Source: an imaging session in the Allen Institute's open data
# When the world slides forward, the mouse jerks and V1 follows

The mouse in this session never ran and had no task. Yet one stimulus kept setting it off. When a field of dots slid forward past its eye, from tail toward nose, it jerked the wheel under its feet on 61% of trials. When the dots slid backward, it did so on 8%.

Its primary visual cortex (V1) seemed to share the preference: more than half of the direction-tuned cells favoured forward motion. But V1's bias appeared only after the first wheel movements, and two higher visual areas favoured other directions. Much of what looks like a sensory preference may be the animal's reaction arriving in cortex, although the bias persisted when the wheel stayed still. V1 also held a few very particular cells. Two answered almost only to conflicting motions, and three spent about half of their session's activity in one spell of darkness.

## The circuit and the experiment

V1 receives the retinal image through the thalamus. Its upper layers feed a ring of higher areas, including the anteromedial (AM), anterolateral (AL) and rostrolateral (RL) areas, which are thought to handle motion and guide action. Motion of the whole scene usually means that the animal is moving. A patch moving against the scene usually means an object.

Excitatory neurons in layer 2/3 of one four-month-old female mouse carried the calcium indicator GCaMP6f. They were imaged for 69 minutes, about 11 times a second, at two depths per area between 121 and 241 µm. There were 658 cells: 220 in V1, 165 in AM, 57 in AL and 216 in RL. "Activity" below means firing inferred from calcium, and "tuned" means beyond a 1% chance level.

The mouse first saw small patches that mapped where each cell looks (its receptive field), then gratings, two minutes of grey and two minutes of black. Then came 2,024 one-second presentations of bright moving dots, half a second apart. The dots filled the screen, or only a central disc roughly 25° wide, or disc and background with different directions. All, 60% or occasionally none of them moved together. "Wide-field" motion below means the background's motion; in seven of eight such trials the disc moved another way. The labels "forward" and "backward" assume the rig's usual layout, with the screen facing the right eye.

Receptive fields could be mapped in 41% of V1 cells, 18% of AM cells and 39% of AL cells. V1's lay on and around the disc. Those of AM and AL lay mostly lower and further out, in the background.

## Forward flow triggers a fast reaction

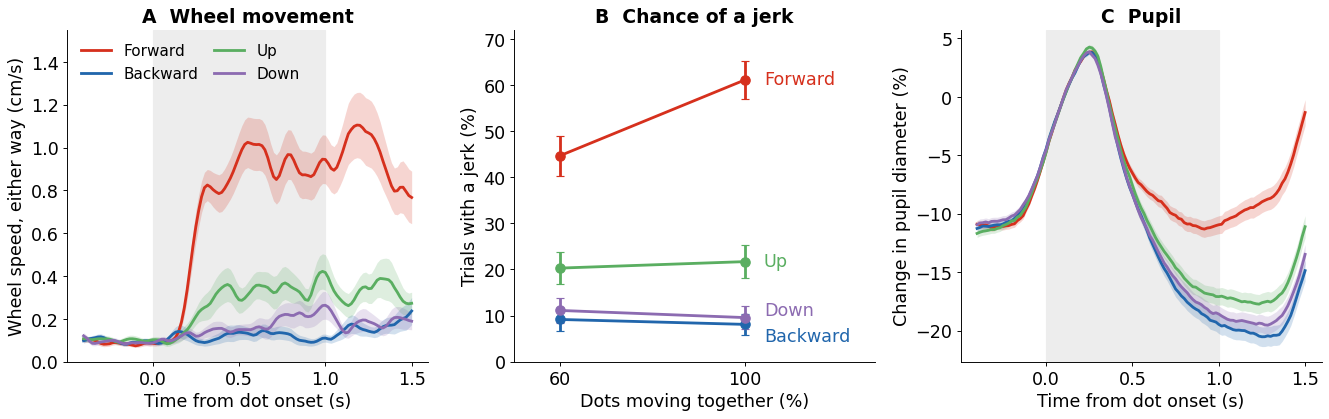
Grey shading marks the dots, and bands and bars are standard errors. Starting from rest, the mouse jerked the wheel (faster than 2 cm/s) on 85 of 139 trials of fully coherent forward motion. The rates were 22% for upward, 10% for downward and 8% for backward motion. Wheel movement on forward trials separated from the rest 0.17 s after the dots appeared, and half of the jerks were under way by 0.3 s. The average jerk was a small push followed by a larger swing in reverse, with a median excursion of 7 mm.

The reaction needed wide motion and grew with its coherence. It fell to 45% when only 60% of the dots agreed, and to 16% when the disc alone moved forward. It weakened from 88% in the first quarter of the dot trials to 49% in the last. It also depended on state: across both coherences it occurred on 22% of trials when the pupil was smallest and on about 70% when the pupil was middling or large.

The pupil reacted too. Bright dots narrowed it by 18–20% for three directions but by only 9% for forward motion. Stray screen light reaching the microscope was the same for all four, so forward dots were not dimmer. Gratings showed no such asymmetry in jerks (5 of 9 forward, 5 of 10 backward), though on very few trials.

Forward flow is what one eye would see if the mouse were slipping backward or turning toward that side. Other work shows that brainstem neurons which stabilise gaze prefer this direction, as do the cortical neurons that project to them (Liu and colleagues, 2023). Here, too, the eye drifted with the dots, two to three times as far forward as backward. My guess is that the jerk is a postural correction or startle driven by such subcortical motion detectors, with a pulse of arousal attached.

## V1's preference for forward motion comes late

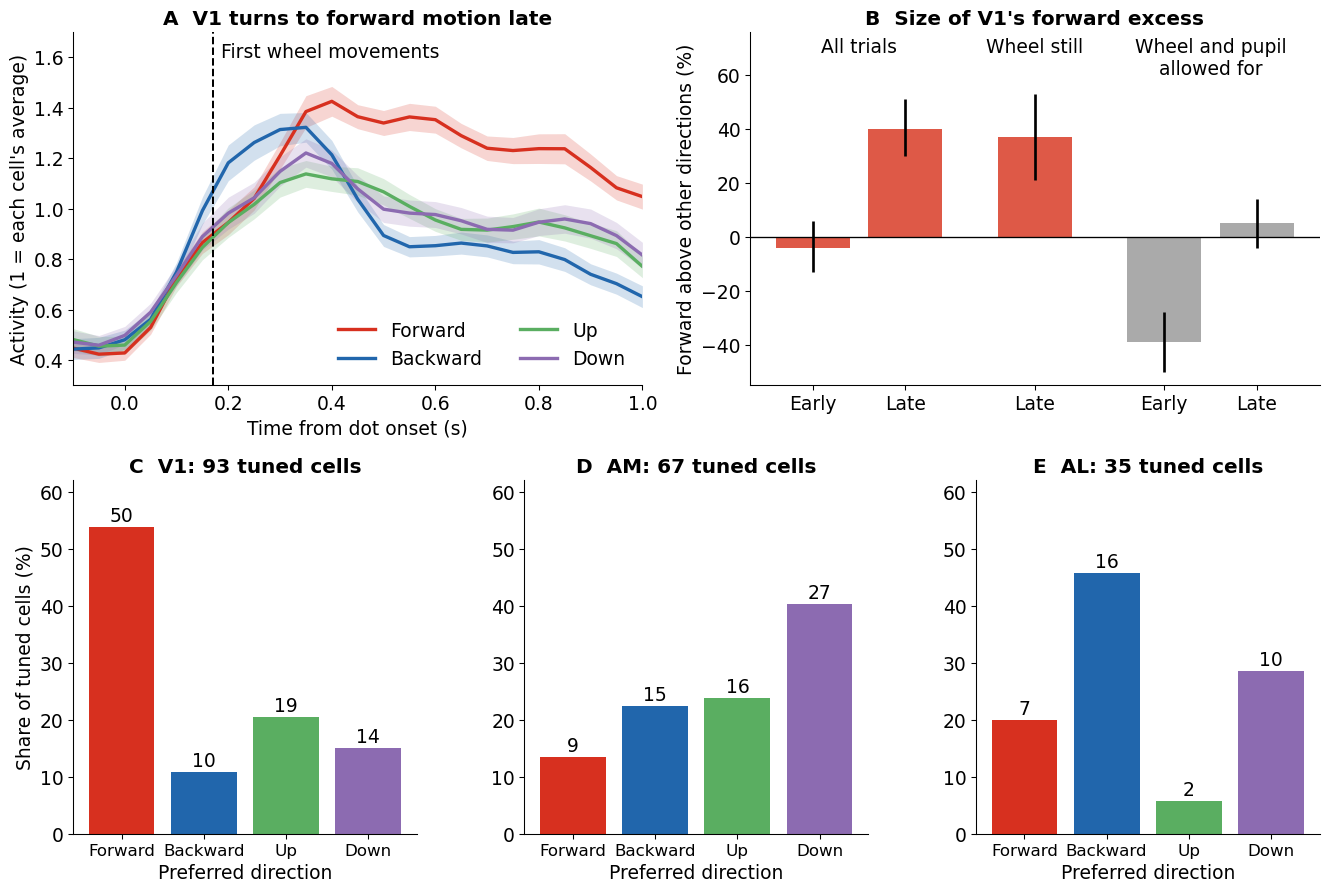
Of 220 V1 cells, 93 were tuned to the direction of wide-field motion. Fifty preferred forward and only 10 backward (panel C). The bias held at both depths and in both halves of the dot trials.

It was missing from the first wave of the response, which backward motion led by 16% (panels A and B, where bars carry 95% intervals). Up to 0.3 s, forward motion drove V1 4% less than the other directions did, and only 8 of the 28 cells already tuned preferred it. The forward excess emerged at 0.35–0.4 s, just after the typical jerk began. In the last half second it reached 40% (interval 30–51%), and 62 of 97 tuned cells preferred forward. Slow calcium is unlikely to explain the wait, since the response to the dots themselves was half grown by 0.15 s.

V1 activity rose around jerks even without forward motion, and on forward trials it peaked later when the jerk came later. Followed moment by moment, the wheel accounted for half to three quarters of the late excess. Allowing for each whole trial's wheel movement, pupil size and eye opening cut the excess to 5% (−4 to 14%). That allowance overshoots, probably because jerks also mark a mouse that was already roused: it opens a 39% deficit in the early response, where there was none.

V1 was also the area most sensitive to state in general. Its activity was 1.8 times higher in the fifth of trials with the widest pupil than in the fifth with the narrowest. The factor was 1.3 in AM, 1.2 in AL and 1.1 in RL. Arousal mainly lifted V1's floor, raising fluorescence by three to four percentage points both before and during the dots.

Two results resist a simple motor explanation. On the 92 forward trials with an almost motionless wheel, the late excess was still 37%. And the cells most boosted by jerks on other trials were only slightly more forward-biased than the rest. The pupil still reacted on the motionless trials, narrowing by 10% against 17–18%, but its size explained little of their excess.

The likeliest reading is a mixture, in which the jerk and its arousal prolong V1's response. There is a precedent in sound-evoked activity in V1, which is largely predicted by the small movements that sounds provoke (Bimbard and colleagues, 2023). The remainder could reflect movements that never turned the wheel, or a slow, truly visual forward signal.

## AM and AL lean away from forward

The higher areas did not inherit V1's bias (panels D and E above). In AM, 27 of 67 tuned cells preferred downward motion and only 9 forward. In AL, 16 of 35 preferred backward motion, 10 downward and 7 forward. Late in the trial, while V1 ran 40% higher for forward motion, AM ran 30% lower and AL 23% lower.

These preferences look sensory. They persisted when the wheel was still, and 85% of tuned AM cells and 80% of tuned AL cells kept the same favourite in both halves of the dot trials. At full coherence, a linear readout identified the background's direction on 86% of held-out trials from V1, 80% from AM and 68% from AL, where chance is 25%.

Backward and downward are the directions in which the ground flows past a walking mouse, and these cells looked mostly at the lower field. They may be matched to ordinary self-motion. That is a guess, because each area was sampled at one spot, and a preference of that spot cannot be told from a preference of the area.

## Some V1 cells favour conflict, and some AM cells agreement

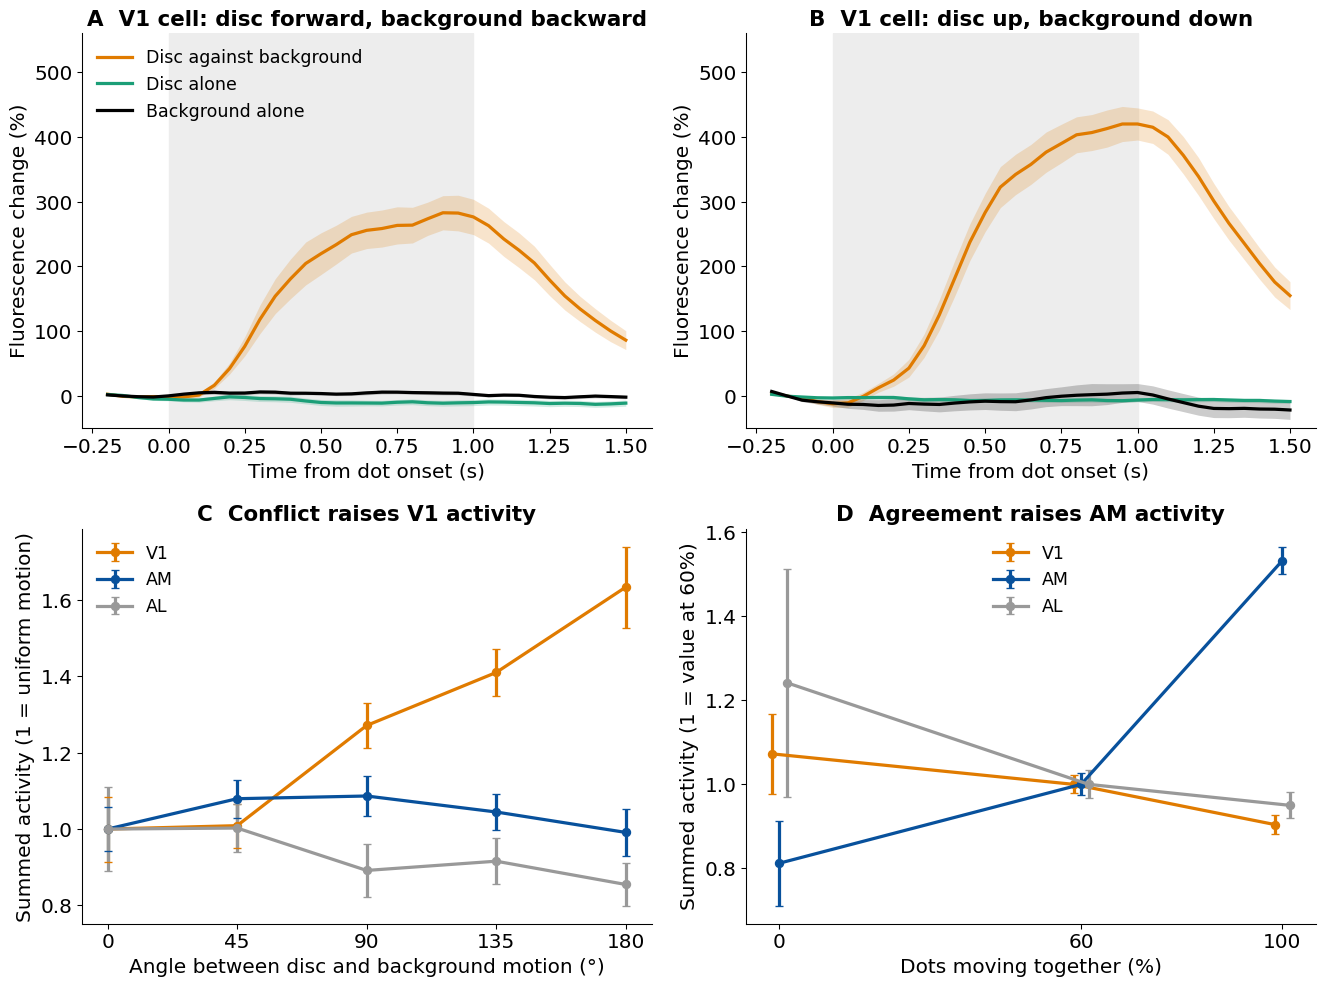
Two V1 cells, 55 µm apart in the upper plane, needed two motions at once. The first (panel A) brightened by an average of 228% when the disc moved forward against a backward background, and it responded on all 22 such trials. It responded on none of 22 trials with the disc alone and none of 22 with uniform backward motion. The second (panel B) brightened by 312% for an upward disc on a downward background, again on 22 of 22 trials. It responded on none with the disc alone and on three with uniform downward motion. Swapping the two directions removed nearly all of each response. The surrounding tissue brightened by less than 10%.

Both cells were most sensitive about 20° from the screen's centre, just outside the disc's estimated rim. They behave like broadly tuned detectors of a motion boundary: turning the disc's motion by 45° left half to four fifths of the response.

They were the extremes of a small group. Sixteen V1 cells grew more active as disc and background diverged, and 11 grew less active, where chance would give about one of each. Cells picked for this property on half of the trials responded at least 2.5 times more to opposed than to uniform motion on the other half. Summed V1 activity was 63% higher for opposed motion (panel C), or 28% with every cell weighted equally. The two champions supplied 45% of the summed increase. At 60% coherence the population effect vanished, although those two cells still responded.

The probable mechanism is direction-specific surround inhibition. Uniform motion silences a cell, and a neighbouring patch moving another way releases it. Somatostatin interneurons are known to supply surround inhibition in V1, but none were recorded here.

AM responded to agreement (panel D). Its summed activity rose by 53% as coherence went from 60% to 100%, but two cells supplied three quarters of that rise; with cells weighted equally it was 18%. Twenty-five AM cells preferred full coherence and seven the noisier motion. The rise persisted on trials without a jerk. V1's summed activity fell by 10%, and AL's barely changed. AM cells probably pool many local motion signals of like direction. This fits the report that coherent motion is favoured in dorsal-stream areas and the lower visual field (Sit and Goard, 2020), although AL was also sensitive to coherence in that study.

Which of four ways a disc moved on a moving background could be read from V1 on 59% of trials, but only at chance from AM or AL (26%). Those cells were mostly looking elsewhere, so their indifference to the disc says little about what the areas can do.

## Three cells wake in the dark

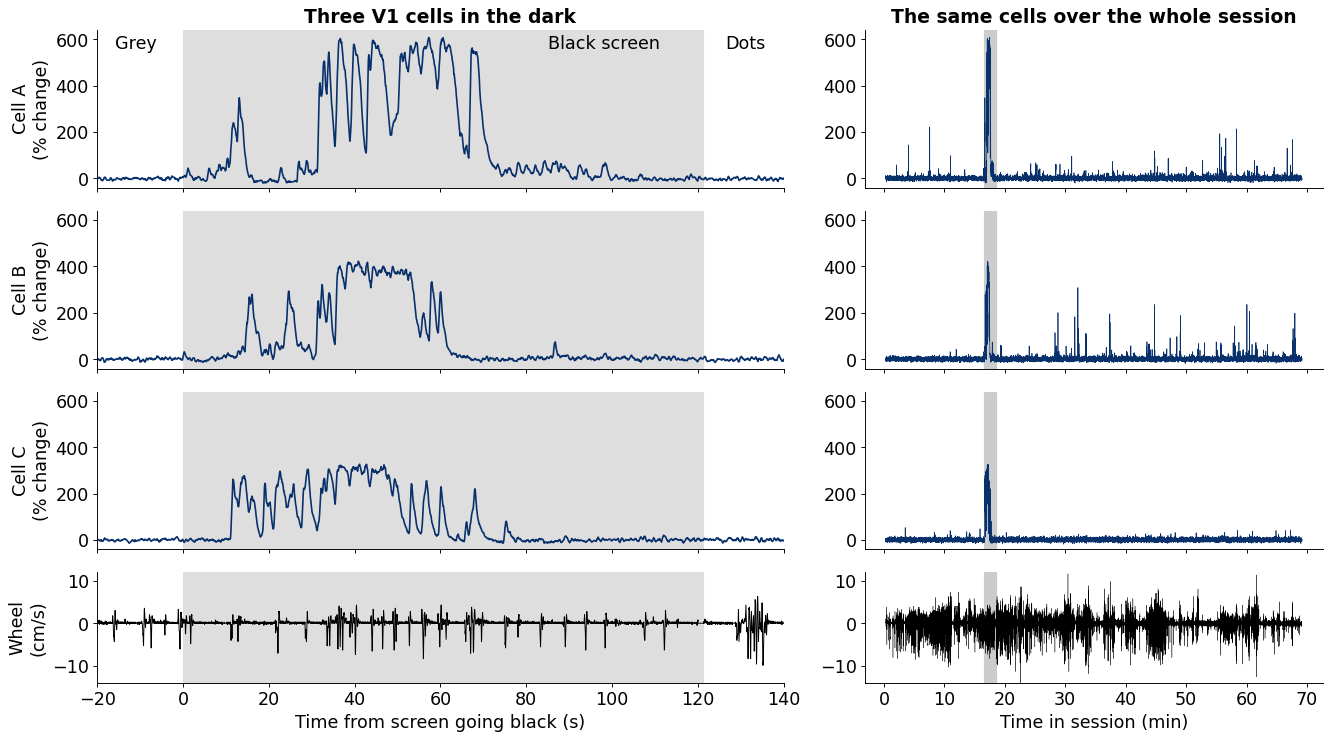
When the screen went black, most of V1 settled at about its grey-screen level (96%). Three cells in the deeper plane, at 223 µm, did something else. They waited 8–14 s and then broke into large bursts that merged into plateaus, peaking at 330–610% above baseline. Each stayed above twice its resting brightness for an unbroken 19–35 s. By about 70 s they had largely stopped, although the screen stayed black for another 50 s.

This block made up 3% of the session but held 44–59% of each cell's activity. The cells spent 35–43 s above twice their resting brightness within it, and 0–9 s in the other 67 minutes. They were separate neurons, 105–272 µm apart. Their raw brightness doubled or tripled while the tissue around them rose by only 4–15%.

Their bursts were tied to movement, but only during that episode. The 18 wheel jerks within it were followed by average rises of 30–77 percentage points. The 571 jerks outside the black block were followed by rises of about one point or less. Six jerks late in the darkness also did little, though by then the mouse was moving only half as much.

Other work shows that, in darkness, movement can release V1 pyramidal cells from inhibition, and that this relationship changes when visual stimuli are present (Dipoppa and colleagues, 2018). My guess is that these cells combine such a release with a slow signal of lost light, which fades as the retina adapts or the mouse calms. There was only one dark period, however, and the three were noticed because they were extreme. Another V1 cell held an equally long plateau during the dots. They may be a passing assembly and not a cell type.

## Early cells, silenced cells and cells that mark the end

Timing differed more within areas than between them. Among cells excited by wide-field dots, the median time to half of the peak was 0.15 s in V1 (105 cells) and 0.20 s in both AM (41) and AL (24). V1 may lead, but by no more than about one imaging frame. Within V1, the middle 80% of cells spread from 0.10 to 0.33 s, and within AM from 0.10 to 0.45 s. Each cell largely kept its place in the order on independent trials (rank correlations of 0.61–0.87). Slow cells probably need more accumulated input to reach threshold.

Twelve V1 cells and ten AM cells were held down by wide-field dots, to a median of 24% and 13% of their activity with the disc alone. In V1 the disc clearly drove most of them, so their suppression looks like surround inhibition. In AM, over half were about as active in the gaps as with the disc, so wide motion may simply silence their ongoing firing.

At least 13 cells (five in V1, six in AM and two in AL) fired mainly when the dots vanished. In V1 and AM they peaked 0.2–0.25 s afterwards. Few such cells were among the suppressed ones, so input signalling the drop in light is more likely than a rebound from inhibition. Light cannot be the whole story, since six were also tuned to the direction just shown, and five of those preferred forward.

## The RL field barely watched the screen

Only 2 of 216 RL cells had a mappable receptive field, which is the chance rate. The mesh of fibres around them had none either, unlike that in the other three areas. The field was not wholly blind: 10% of its cells were direction-tuned, and direction could be read from it on 41% of trials.

It had activity of its own. About five times a minute the field gave a brief surge, during which its cells were three times as active as usual and the other areas did not join in. Surges were three times more common with the smallest pupil than with the largest, and they mostly came while the wheel was still.

RL borders the whisker cortex, so this field may lie near that border or look below the mapped part of the screen. The surges could be ordinary resting bursts. Epileptiform events have been reported in one of five mice of this same line (Steinmetz and colleagues, 2017), and a local form of them cannot be excluded. This field should not be taken as typical of RL.

## What this one mouse shows

In these patches of cortex, a few V1 cells signalled local disagreement in motion and a group of AM cells signalled wide agreement. One direction of flow also changed the animal's state within a fraction of a second, and V1's apparent direction preference changed along with it. The counts and timings are measurements from a single session, while the pathways proposed for them are untested. A tuning curve averaged over one second, even in a mouse that never runs, can hold both what the animal saw and how it reacted.

